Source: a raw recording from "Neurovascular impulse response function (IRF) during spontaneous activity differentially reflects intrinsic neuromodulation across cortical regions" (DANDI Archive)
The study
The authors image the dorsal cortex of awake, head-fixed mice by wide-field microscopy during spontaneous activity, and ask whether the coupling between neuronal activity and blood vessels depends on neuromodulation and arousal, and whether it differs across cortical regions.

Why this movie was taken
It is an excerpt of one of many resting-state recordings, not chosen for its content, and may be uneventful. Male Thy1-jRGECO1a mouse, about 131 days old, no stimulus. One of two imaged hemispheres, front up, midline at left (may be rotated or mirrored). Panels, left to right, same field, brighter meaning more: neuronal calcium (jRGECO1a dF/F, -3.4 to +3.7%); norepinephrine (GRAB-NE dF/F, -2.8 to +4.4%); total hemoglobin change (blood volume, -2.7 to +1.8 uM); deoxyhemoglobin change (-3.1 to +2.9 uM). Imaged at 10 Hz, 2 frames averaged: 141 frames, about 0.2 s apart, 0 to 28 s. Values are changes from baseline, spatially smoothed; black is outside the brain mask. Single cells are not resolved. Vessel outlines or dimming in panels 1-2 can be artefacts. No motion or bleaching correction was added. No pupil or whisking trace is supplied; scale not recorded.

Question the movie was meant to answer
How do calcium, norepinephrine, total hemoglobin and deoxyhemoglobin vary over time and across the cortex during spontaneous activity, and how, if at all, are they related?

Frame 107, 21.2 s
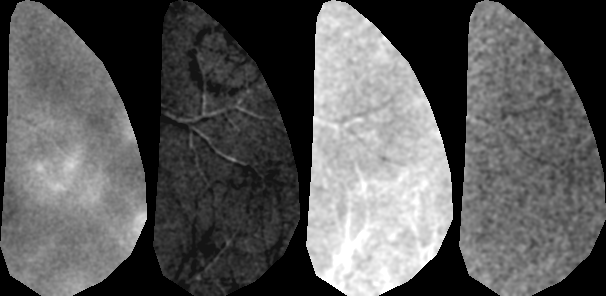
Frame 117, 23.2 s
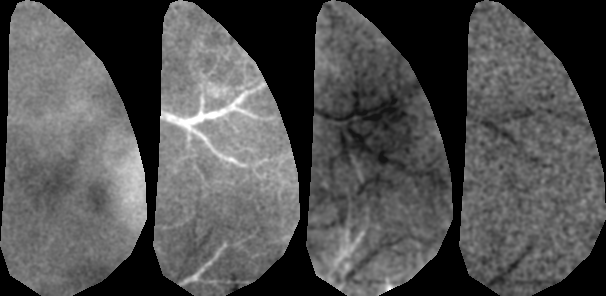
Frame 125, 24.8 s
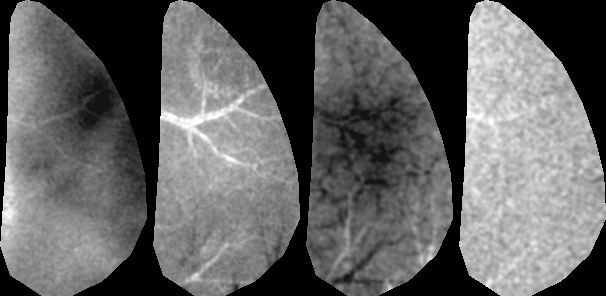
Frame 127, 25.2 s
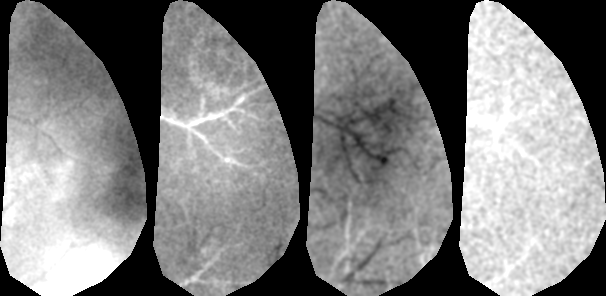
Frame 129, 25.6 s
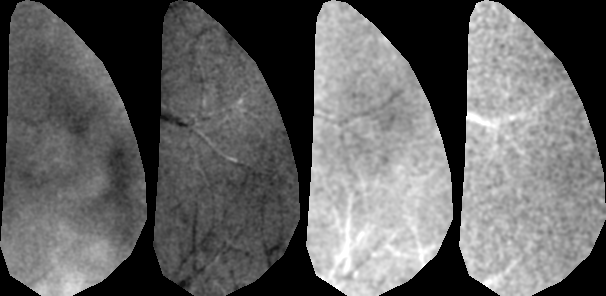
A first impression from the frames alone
Norepinephrine signal jumps after blood volume has already bottomed. Seen: total hemoglobin is already low at 23.2 s. My earlier note then records GRAB-NE jumping by about 1.6% within 0.2 s at 23.4 s and holding to 23.8 s at nearly steady blood volume; it is still bright at 24.0 s. Elsewhere GRAB-NE mirrors blood volume, which lost absorption alone could produce, so this break from the mirror is the best candidate for real transmitter release. Inference: norepinephrine may hold vessels constricted after something else starts the loss, or both may follow one arousal signal. Deoxyhemoglobin was rising, so some optical contamination remains possible.

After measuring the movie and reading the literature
Norepinephrine sensor jump, source not settled
In one event in one recording, a norepinephrine sensor brightened by about 1.6% within 0.2 seconds while blood volume stayed steady; it is real in the data, but it looks more like the recording's own fast optical fluctuation than proven transmitter release.

Untested first: no NE-insensitive sensor, raw reflectance, full-rate data or behaviour trace exists here for 23.4 s. Whether the jump is transmitter cannot be decided from this clip.

Seen. In one event, GRAB-NE rises 1.6-1.8% between 23.2 and 23.4 s over the whole hemisphere while total hemoglobin changes by less than 0.1 uM, and stays high for three frames. It is the largest residual of the clip after regression on both hemoglobin signals (about +2% against SD 0.59); allowing leads and lags halves it. NE had been climbing for two seconds as volume fell, so only the extra jump follows the minimum. Deoxyhemoglobin stepped up in that frame.

The jump by itself is ordinary: 8 such steps at steady volume occur in this clip, 6 up and 2 down, and 7 in the other five movies. Its level and persistence are not ordinary, and 0 of 5 other movies show the same brief plateau.

Inferred: a mainly optical fluctuation is the likeliest source, about 55%. Fast NE variation is similar in 5 of 6 movies. In 3 of 3 movies of this mouse it goes with blood volume in the opposite sign to the slow mirror, although rec_16124038 goes the other way. The event's map resembles the fast and slow-blood maps and the falls at frames 107 and 129, whereas pupil-linked NE maps do not resemble fast maps in 3 of 3 movies. Half the map can nevertheless be fitted as uniform.

Against this reading: hemoglobin models do not remove the event and fast coefficients predict almost none of it. Excursions in this clip favour brightening. NE residuals follow pupil in 3 of 3 NE movies, including this mouse, so the channel carries arousal-linked signal. Kinetics are only a weak guide: the 0.4 s drop disfavours decay of 2 s or slower (P 0.044 or less) but allows 0.75 s (P 0.195).

Processing could contribute. The 10 Hz data, averaged in pairs, can alias pulsation; the 28 s excerpt and selection after looking inflate rarity; display clipping hides vessels; hemoglobin-based correction can leave or add blood signal (PMC11177117).

Nearest opened paper: PMC12119086, where widefield GRAB-NE1m resembled GFP. The dataset abstract already reports NE-associated vasoconstriction; the paper itself was not found. What remains is one unexplained jump.

Verdict: observation confirmed; its reading as release, about 25%, is not established.

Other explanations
Real NE rise, brief or longer with noise on top, about 25%. For: largest residual, lopsided rises, partly uniform map, NE stays at or above 0.64% from 118 to 128; NE residuals follow pupil in 3 of 3 NE movies with pupil (r 0.67, 0.67, 0.83; acetylcholine 0.10), so the channel does carry arousal-linked signal, including in this mouse. Against: drop and bounce, map similar to fast and HbT maps, similar steps both ways, no behaviour trace.
NE holds vessels constricted after another trigger, about 8%, included in the above. For: HbT stays at about -1.1 to -1.4 uM to frame 125. Against or neutral: timing does not test it; the strongest anticorrelation has HbT first by 0.2 s in 2 movies, NE first by 0.2 s in 1, and zero lag in 2, that is within one frame.
Axial motion, defocus, lamp change, about 12%. For: whole-field step with same-frame HbR step. Against: small in-plane shift, structured map. Axial motion not testable.
Hemoglobin absorption alone, instantaneous, about 3%. For: coefficient -0.7% per uM. Against: HbT did not move at the step.
Unknown, about 5%.

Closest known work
Nearest opened: PMC12119086. Same: widefield GRAB-NE1m in mouse cortex, with responses similar to GFP, so blood can mimic NE. Differs: behaviour-averaged, no simultaneous HbT. Left as new: only one unexplained jump at steady HbT, which is not a finding by itself.
PMC11177117 (opened): this type of microscope and correction, with acetylcholine sensor; no NE.
PMC10272411 (opened): GRAB-NE rise 1.37 s, half-decay 14.5 s after puffed NE in cultured rat hippocampal slices; includes transmitter clearance, so it is not the sensor's limit in vivo.
PMC12692548 (passages opened): review of noradrenergic slow vasomotion; it cites Hauglund 2025, not opened.
PMC10923894 (abstract only): noradrenergic effects on neurovascular coupling in awake mice.
PMC7645030 (opened): no matching passage.
PMC6533151 (original GRAB-NE paper as recalled): not in the open collection.

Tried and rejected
Regression on HbT, HbR, both, calcium, derivatives; per pixel; lagged ridge: residual shrinks but survives, so absorption alone rejected. In-plane motion rejected. Vessel versus tissue step not used because vessels clip. Aliased heartbeat: peak 1.88 Hz, 4.6 times median here, 9.8 times at 2.03 Hz in rec_16124004; suggestive only. My earlier argument that fast steps are symmetric was dropped: residual steps above 0.9 are 15 up and 14 down, but raw steps above 1% are 14 up and 5 down. My earlier claim that the sensor cannot fall this fast was also dropped: tau 0.75 s fits. rec_16124038 as clean positive control rejected: its NE panel shows vessel dipoles suggesting motion.

